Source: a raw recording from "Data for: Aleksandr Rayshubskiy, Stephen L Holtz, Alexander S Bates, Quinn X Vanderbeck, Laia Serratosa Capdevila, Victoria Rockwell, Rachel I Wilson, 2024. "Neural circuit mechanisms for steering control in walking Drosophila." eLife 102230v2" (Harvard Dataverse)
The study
Work on steering in walking Drosophila. This deposit holds 177 two-photon trials of the central complex, from four experimental and four control flies. File labels suggest pump puffs (presumably ATP) meant to activate P-EN1 neurons through the channel P2X2 while E-PG compass neurons are imaged; controls lack the P-EN1 driver. All of this is inferred.

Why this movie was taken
It is one trial of many (experimental fly 17, trial 18), not chosen for its content and possibly uneventful. The fly is inferred to be tethered on a ball; walking is not shown. Top: green is inferred GCaMP6f in E-PG neurons (brighter when calcium rises), magenta the red detector, source unknown. Bottom: green dF/F of the same field, black-red-yellow-white for 0 to 3.7, relative to each pixel's 20th percentile. 250 frames, 0.2421 s each, 0 to 60.5 s. Inferred puffs at 7.6, 17.6, 31.5, 40.0 and 54.2 s, from an unlabelled channel; dose and site unrecorded. Each frame averages 3 volumes of 16 planes, so depths overlap. Smoothed, no motion correction: brain movement can change dF/F. Neuropil not named (possibly ellipsoid body, oblique); orientation and scale unknown.

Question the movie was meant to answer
Does the green signal change during the trial, where in the field, and is any change related in time to the puffs?

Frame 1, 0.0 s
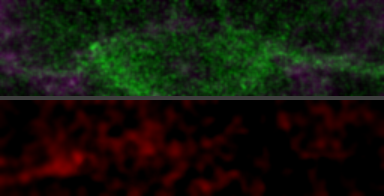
The E-PG neurons here are compass cells of the fly's central complex. In other work, each fills a wedge of the ellipsoid body and sends an axon to the protocerebral bridge and the gall. Recurrent excitation and broad inhibition confine their activity to one bump, whose position tracks heading. P-EN1 neurons take input in the bridge and project back to the ellipsoid body with an offset, so when the fly turns, the more active side pushes the bump around. Here ATP puffs should open P2X2 in P-EN1 cells, testing whether driving them moves or reshapes E-PG activity.

At this moment, 7.6 s before the first inferred puff, the compass neurons are near their resting calcium level. GCaMP fills a broad, arched neuropil, probably the ellipsoid body seen obliquely, with two denser limbs, a dimmer middle and thin processes leaving both flanks. That raw brightness mixes expression, arbor density and calcium. dF/F is low and patchy, modestly raised where one lateral process meets the neuropil and on the adjoining limb, and almost absent from the opposite limb. This could be weak, lopsided E-PG activity, but a slight brain shift along a bright strand would look similar, and no clear bump stands out yet.

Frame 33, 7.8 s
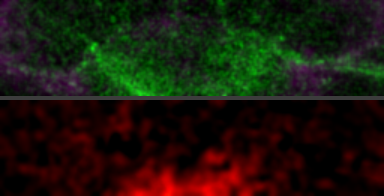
The compass neurons were already carrying a weak bump of their own before the first inferred puff, and calcium then rose in a new place just after it. One limb held a patch near 0.9 at 0.7 s, then both fell quiet. At 5.6 s the other limb was faintly active, and by 5.8 to 6.1 s activity lay across the arch and in the first limb, as if a bump slid round the ring. It stayed in that first limb, near 0.8, at 7.3 to 7.5 s. By 7.8 s, about 0.2 s after the puff, a stronger rise, above 1, spans the neuropil's cut-off margin, including the dimmer middle and the near ends of both limbs. Raw GCaMP brightens there too.

P2X2 opening could depolarize P-EN1 cells, which would excite E-PG arbors in the ellipsoid body; P-EN activation does excite E-PG cells in dissected brains (PMC5440168). The new rise lies beyond the pre-puff bump, so simple growth of that bump explains it poorly. A turn could still have begun to carry the bump along the margin, and puff pressure could have shifted bright tissue into view. This one coincidence cannot separate these causes.

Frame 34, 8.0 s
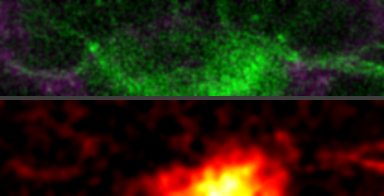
E-PG calcium is now rising steeply and gathering on one side of the neuropil, about 0.4 s after the first inferred puff. In one frame, peak dF/F goes from about 1 to about 3, centred between the dim middle and one limb. The opposite limb, which shared the earlier rise, falls back towards baseline, and raw GCaMP shows the same exchange. Activity has therefore become lopsided rather than rising everywhere.

This is what the ring circuit would be expected to do when one sector wins: those E-PG cells excite each other, probably through P-EN1 partners too, while broad inhibition quiets the rest. Puff-driven P-EN1 input could have tipped it, and so could a turn.

Thin dF/F streaks now follow the processes on both flanks. Axonal calcium could cause them, but so could a brain shift, so movement probably contributes. A small sideways shift poorly explains so large and broad a rise; tissue entering from beyond the cut-off margin remains possible.

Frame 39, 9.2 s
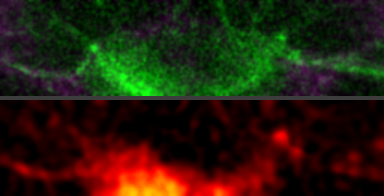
The E-PG activity did not stay with its first sector: it peaked and then travelled across the neuropil to the limb that had fallen quiet. Calcium on the first side reached the top of the dF/F scale at 8.3 to 8.5 s, spread toward the middle by 8.7 s, was strongest there at 9.0 s, and by 9.2 s centres near the opposite limb, at about 2. The first side has dropped steeply, so this is a moving bump rather than general excitation. The neuropil's bright corners barely moved, so tissue drift explains it poorly.

Such a shift is what lopsided P-EN1 input would do, exciting E-PG cells ahead of the bump while inhibition and calcium clearance empty its wake. A turn or the puff about 1.6 s ago could supply that bias.

Two spots beside the first limb brightened in place, peaking near 8.5 to 8.7 s before fading. I previously favoured movement for the flank signals; these spots look more like calcium in E-PG neurites.

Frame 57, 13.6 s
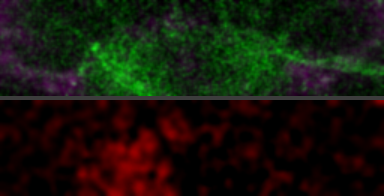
The E-PG bump settled in the limb it had travelled to, then weakened over about four seconds. At 10.0 s it is compact there, with dF/F still near 2, while the first limb is dark, as broad inhibition around one active sector would predict. It retreats toward the cut-off margin by 10.7 s and reaches toward the middle at 11.4 s. It regathers in the same limb at 12.1 to 12.9 s, and only weak, patchy dF/F remains there at 13.6 s.

No puff falls in this interval, so the back-and-forth shift needs no new ATP. Small turns could drive it, and so could axial brain movement, since the raw limb alternates between a sharp band and a rounder mass. GCaMP6f usually decays faster than this, so recurrent firing probably sustained the signal. The decline could mean a fading P-EN1 drive, slower walking, or a bump partly beyond the margin.

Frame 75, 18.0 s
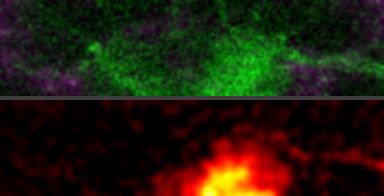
The second puff is followed by the same E-PG response as the first, which makes chance less likely. The compass neurons were nearly silent from 14.3 to 15.8 s, then a modest bump re-formed in the limb that held it before, peaking near 1.7 at 17.0 s. It was already weakening at 17.3 and 17.5 s, before or at the puff, and by 17.7 s only faint haze remained in both limbs. By 18.0 s, about 0.4 s after the puff, calcium near 3 fills the opposite limb and the adjoining middle, about where activity gathered at 8.0 s.

The pre-puff bump was on the other side, so this is not simply its continued growth. Local P2X2 drive of P-EN1 cells would probably excite one fixed E-PG sector. Broad inhibition may keep the old sector silent, but it need not have ended the old bump, because that decline began before the puff. P-EN activation does excite E-PG cells in dissected brains (PMC5440168). No activity crosses the visible middle or arch between the two positions, so the new sector appears to light up in place.

A streak again follows one flank process, so puff-locked brain movement may contribute; a stereotyped turn also remains possible.

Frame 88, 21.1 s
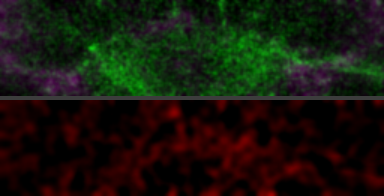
The second E-PG response peaked and collapsed within about three seconds, with only a brief crossing. Calcium in the first limb saturates the dF/F scale by 18.2 s and until 18.7 s, then spreads through the middle into the opposite limb by 19.2 s. At 19.4 s both limbs hold about 1.5. The opposite patch is gone by 19.9 s, while the first limb keeps a plateau near 1.2 until 20.4 s and fades to baseline by 21.1 s.

The shared onset suggests that P-EN1 drive recruits a fixed sector, whereas the different outcomes suggest that turning, walking or the circuit's prior state governs what follows. The steep fall from the peak fits driven firing stopping and GCaMP clearing; the plateau needs some continued firing, through residual P-EN1 drive or the circuit's own recurrent excitation.

The two spots beside the first limb brighten again, strong at 18.5 to 19.0 s, supporting calcium in E-PG neurites. Yet at 19.0 s both limbs sharpen into bands and the far flank process appears, so puff-locked axial movement could explain part of the spread.

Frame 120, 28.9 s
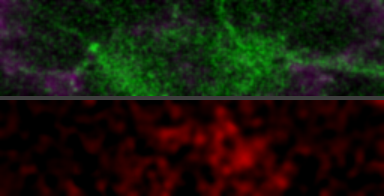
A clear bump re-formed in the opposite limb only just after the second response ended, and activity later changed sides without any inferred puff. By 21.4 s calcium is rising in the limb where the first-puff bump settled, and at 21.6 s it reaches about 2, some 4 s after the puff. The second response therefore also gave way to activity on the other side, later than the first did. At 21.9 to 22.4 s this activity extends up into the arch of the neuropil, then it stays near 1 until about 24 s and fades by 25 s, leaving a faint patch at the margin near the middle at 26.2 s. From 26.7 s the other limb, the one the puffs recruited, is active, mostly in its upper part, reaching roughly 1.1 at 27.7 s. By 28.9 s it loosens and reaches into the arch.

This looks like the circuit's own bump, perhaps moved by turns. Activity in the arch suggests that the far side of the ring is partly visible and that the bump can occupy it. Since E-PG cells can occupy the puff-recruited limb unaided, location alone is poor evidence for P-EN1 drive; the puff-locked timing and roughly threefold larger rise are stronger. The thin process above that limb sharpens at 27.7 s, so axial movement may contribute.

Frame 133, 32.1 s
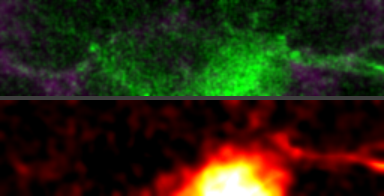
The third puff recruits the same E-PG sector again, this time from near silence. Before it, a weak bump passed from that limb into the arch at 28.9 to 29.2 s and reached the opposite limb at 29.9 s, with dF/F near 0.9. The graded positions suggest a slow slide around the ring, though the signal is barely above background. By 31.1 s it had faded, and at 31.6 s, about 0.1 s after the puff, both limbs were still near baseline. By 31.8 s the recruited limb is already near 2, and by 32.1 s calcium saturates the dF/F scale there and along the cut-off margin, while the opposite limb is dark.

The three puffs found activity in different states but were followed by a rise in the same sector. This strengthens the case for fixed, local P-EN1 drive over a chance overlap with the circuit's own bump. A reflex turn remains possible.

The two spots and the lateral process on that side brighten too, probably because calcium rises in E-PG neurites outside the neuropil. A second strand also comes into view there, so some movement is likely, though the opposite corner stays put.

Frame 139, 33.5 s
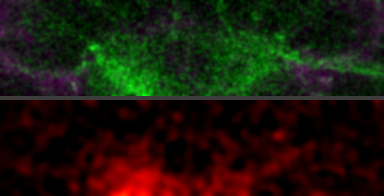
The puff-recruited E-PG sector now shuts down, and weaker activity appears in the opposite limb. Calcium stays at the top of the dF/F scale until 32.8 s, about 1.3 s after the third puff, then falls from near 3 at 33.0 s to near baseline by 33.5 s. Activity reaches along the margin into the middle at 32.8 to 33.3 s, and by 33.5 s centres in the opposite limb at roughly 1.2. This resembles the first puff's crossing, but weaker.

Such a fall suggests that firing stopped abruptly, with GCaMP6f clearing behind it. Fading P-EN1 drive could release the forced sector, letting inhibition and the fly's own heading or turning input reposition the bump. Sliding and re-forming remain hard to separate.

The two spots peak around 32.6 to 32.8 s, a little after the neuropil, and outlast its steepest drop. Calcium handled more slowly in E-PG neurites could explain this, though the limb sharpens into a band at 32.8 s, so axial movement may contribute.

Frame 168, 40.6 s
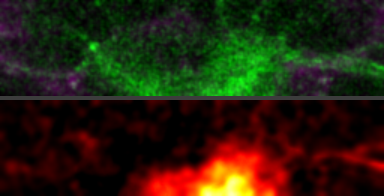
The fourth puff again overrides the E-PG circuit's own bump and drives the same sector. After 33.5 s, activity left the opposite limb and appeared faintly in the puff-recruited one from about 34.5 to 37.4 s, with dF/F below about 1. By 37.7 s it had switched back to the opposite limb, where it strengthened to about 1.5 at 39.8 s. No puff fell in that stretch, so these side changes probably reflect turns or internal drift. At 40.3 s, just after the puff, calcium spreads along the margin and middle. By 40.6 s, about 0.6 s after the puff, it exceeds 3 in the recruited limb, extends through the middle along the margin, and has left most of the opposite limb.

As at the second puff, the bump had been on the other side, which favours P-EN1 drive of a fixed sector with inhibition quieting its rivals. The bridge along the margin could be a sweep in progress or broad recruitment. The forked flank process brightens too, through axonal calcium or puff-locked movement, but the two spots show no clear rise yet.

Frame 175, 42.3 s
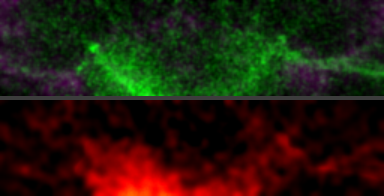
The fourth response ends as the first and third did: the driven E-PG sector releases and activity reappears in the opposite limb. Calcium saturates the scale in the recruited limb from 40.8 to 41.3 s, falls to about 2 by 42.0 s, and is near baseline across most of that limb by 42.3 s, 2.3 s after the puff. In that last frame step the opposite limb rises to roughly 2. Because most of the opposite limb stayed dark throughout the peak, the extension through the middle at 40.6 s now looks like broad recruitment rather than a sweep.

Waning P-EN1 drive would let inhibition and heading inputs re-seat the bump, here on its pre-puff side. The switch is fast, yet the middle of the margin stays active, above 1, from 41.5 to 42.3 s, so a quick slide along it is as likely as a jump.

The spots brighten after the neuropil, peaking near 41.1 to 41.3 s, whereas the forked process rises in step with it, and the far flank changes little. This favours calcium in the recruited cells' neurites over whole-brain movement, though axial movement is not excluded.

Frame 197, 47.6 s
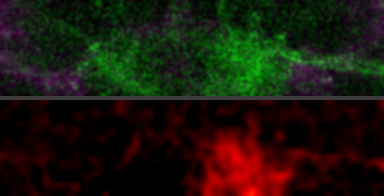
After the fourth response, the E-PG bump held the opposite limb for about three seconds, then faded and appeared in the puff-recruited limb with no puff to drive it. Calcium peaks near 2.8 at 42.5 to 43.0 s, moves toward the margin and middle by 43.2 to 43.5 s, wavers there near 2 at 44.2 s, and forms a broader patch near 1.2 in the same limb at 44.9 to 45.2 s. From 45.7 to 46.9 s only faint patches remain, mostly along the margin. By 47.1 s the puff-recruited limb holds about 1.4 at the margin, and by 47.6 s activity of about 1.3 fills much of that limb, while the opposite limb is dark.

Recurrent excitation probably sustained the bump until heading or turning input shifted it, with inhibition keeping one side active. The marginal patches, followed by a rise that starts at the margin, hint at a passage through the middle, but they are weak enough that fading and re-forming fits too. The new activity, over 7 s after the last puff, is far below the puff-locked peaks, so it resembles the circuit's own bump more than lingering P-EN1 drive.

The limb sharpens and processes brighten on both flanks at 43.2 s, but the peak came before this, so axial movement does not readily explain its size.

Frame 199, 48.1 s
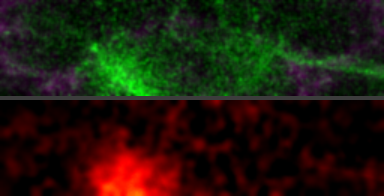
The E-PG circuit switches sides on its own here, about 8 s after the fourth puff and in roughly half a second. The bump in the puff-recruited limb drops from about 1.3 to a weak haze by 47.9 s, when both limbs are faint and about equal. By 48.1 s the opposite limb holds a compact bump near 1.8, strongest at the cut-off margin, and the recruited limb is near baseline.

Calcium falls on one side as it rises on the other, as expected if broad inhibition lets only one sector win. A fast turn, relayed by P-EN input, probably moved the bump. The visible middle never lights up, so it either jumped or passed through ring beyond the margin. The neuropil's corners and the flank process stay put, making sideways drift unlikely.

Since an unforced switch can be this fast, the quick side changes after puffs need no waning P-EN1 drive; timing and amplitude remain the better evidence for a puff effect.

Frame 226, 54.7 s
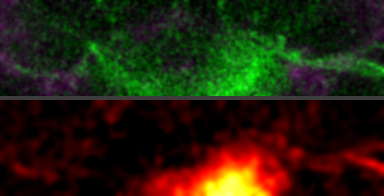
The fifth puff again recruits the same E-PG sector, so all five inferred puffs are followed by a large rise there. The bump that switched sides on its own held that limb at about 1.3 to 2 until 49.8 s and dipped almost to baseline at 50.3 s. It re-formed in the same limb, at 1.3 or a little more, near 51.0 s and was gone by 51.8 s. Only weak activity, up to about 1, then lay at the margin near the middle around 53.3 s. At 54.4 s, just after the puff, calcium rises along the margin. By 54.7 s, about 0.5 s after the puff, it exceeds 3 in the recruited limb and tapers along the margin into the middle, while the opposite limb is near baseline.

Local P-EN1 drive probably imposes this position whatever the circuit was doing. Unforced bumps in this limb reached only about 1.4, making spontaneous drift a poor explanation. A stereotyped turn evoked by the puff is still possible, and the driver-less controls would test whether ATP or pressure alone suffices.

The forked process brightens beside the recruited limb, but a faint far-flank streak and a sharper opposite limb suggest some axial movement too.

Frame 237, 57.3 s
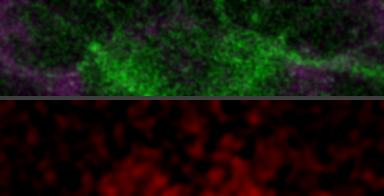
The fifth driven response peaks and then dies away within the same E-PG sector, without an immediate handover to the other side. Calcium saturates the dF/F scale by 54.9 s, about 0.7 s after the puff, and is still saturated at 55.2 s, while the opposite limb is dark. It is still near 3 at 55.9 s, about 2 at 56.4 s and little above 1 at 56.9 s. By 57.3 s, both limbs hold only faint, similar patches.

The fall takes longer than GCaMP6f clearing usually would, so firing probably waned gradually as P-EN1 drive faded. With no strong rival bump to inhibit it, the sector could simply run down. After the first, third and fourth puffs the opposite limb was active within about 2.3 s; after the second the recruited limb lingered, as here, and a lasting bump formed opposite only after about 4 s. The speed of handover therefore probably depends on circuit state or turning rather than on the puff itself.

The two spots again light up after the neuropil, by 55.2 s, and fade over the next second, supporting calcium in E-PG neurites. A faint far-flank streak persists to 55.6 s, so some movement remains possible.

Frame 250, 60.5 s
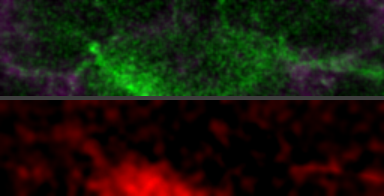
After the fifth response fades, the E-PG circuit re-forms its own modest bump with no new puff. Faint activity lingers along the puff-recruited limb's margin at 57.8 s, and at 58.1 s weak patches lie on both sides of it. By 58.3 s the opposite limb is active, about 4 s after the puff, and it reaches roughly 1.5 at 59.0 to 59.3 s. Calcium then shifts along the margin toward the middle at 59.5 and 60.0 s and returns to that limb by 60.5 s. The graded positions suggest a sliding bump, probably moved by small turns, although this limb narrows from a rounded mass to a band and flank streaks appear, so axial movement may contribute.

All five driven responses were thus followed by activity in the opposite limb, so they differ mainly in how quickly the bump is re-seated there.

Overall, E-PG calcium rose in the same sector after all five inferred puffs, well above its unforced activity. That fits local P-EN1 drive, but this trial alone cannot exclude pressure artefacts or evoked turns; that needs control flies and walking data.

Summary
E-PG compass neurons keep one sector active through recurrent excitation and broad inhibition, and in other work P-EN activity helps move that bump as the fly turns (PMC5440168). Here a weak bump of E-PG calcium came and went at first. After inferred puffs at 7.6, 17.6, 31.5, 40.0 and 54.2 s, calcium rose steeply within about 0.3 to 0.6 s in the same limb of the neuropil (probably the ellipsoid body), while the opposite limb fell or stayed quiet. Each response reached the top of the dF/F scale, then faded over one to three seconds. Activity then appeared in the opposite limb every time: by 9.2, 33.5 and 42.3 s after the first, third and fourth puffs, and later, at 21.4 and 58.3 s, after the second and fifth. Between puffs, weaker bumps formed, faded and changed sides, sometimes through the margin or the arch, and once within half a second at 48.1 s. ATP-driven P-EN1 cells probably imposed the fixed position, after which inhibition and heading or turning input re-seated the bump.

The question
The movie answers this largely for timing and place. Green signal clearly changes, mostly in the two limbs and the margin between them, with smaller changes in the arch and lateral processes. Large rises in one limb follow all five inferred puffs, as at 8.0, 18.0, 32.1, 40.6 and 54.7 s. At 31.6 s both limbs were near baseline, making the rise by 32.1 s the cleanest case; before the first, second and fourth puffs, a bump was in the opposite limb. Unforced activity reached only about 1.4 in the recruited limb (47.1 s) and about 2 opposite (48.6 s). Another trial of this fly shows large rises on the same side after all five of its puffs. Two driver-less control trials do not: one shows bumps on both sides with no consistent relation to ten puffs, and the other shows no clear activity at all, so it says little. This argues against a pressure artefact alone, but puff times are inferred, the controls are few, and movement or evoked turns remain possible.

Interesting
First, similar driven responses were handed over at different speeds: activity appeared opposite about 1.6 to 2.3 s after three puffs, and lastingly only about 4 s after the second and fifth, when the recruited limb kept a lingering signal. Prior bump position, turning or residual drive may set the delay. I am fairly sure of the variation, not its cause. Aligning many trials to walking and pre-puff position would test it.

Second, the bump switched limbs within half a second at 48.1 s, without a puff, whereas near 29 s weak activity seemed to slide from one limb to the other over the arch. The fast switch may be a jump, or a slide too quick to see. I am fairly sure of the switch, unsure of the route. Imaging the whole ring faster, with ball rotation, would distinguish these.

Third, two spots beside the recruited limb reached half their rise about 0.2 to 0.4 s after the neuropil following every puff, while the nearby lateral process rose almost with the neuropil. Slower calcium handling or signal spread in E-PG neurites could explain this. I am fairly sure of the delay, since the spots never saturate, but not of its cause: it spans only one or two frames, and axial movement may contribute. Sparse labelling, motion correction and faster imaging would help.

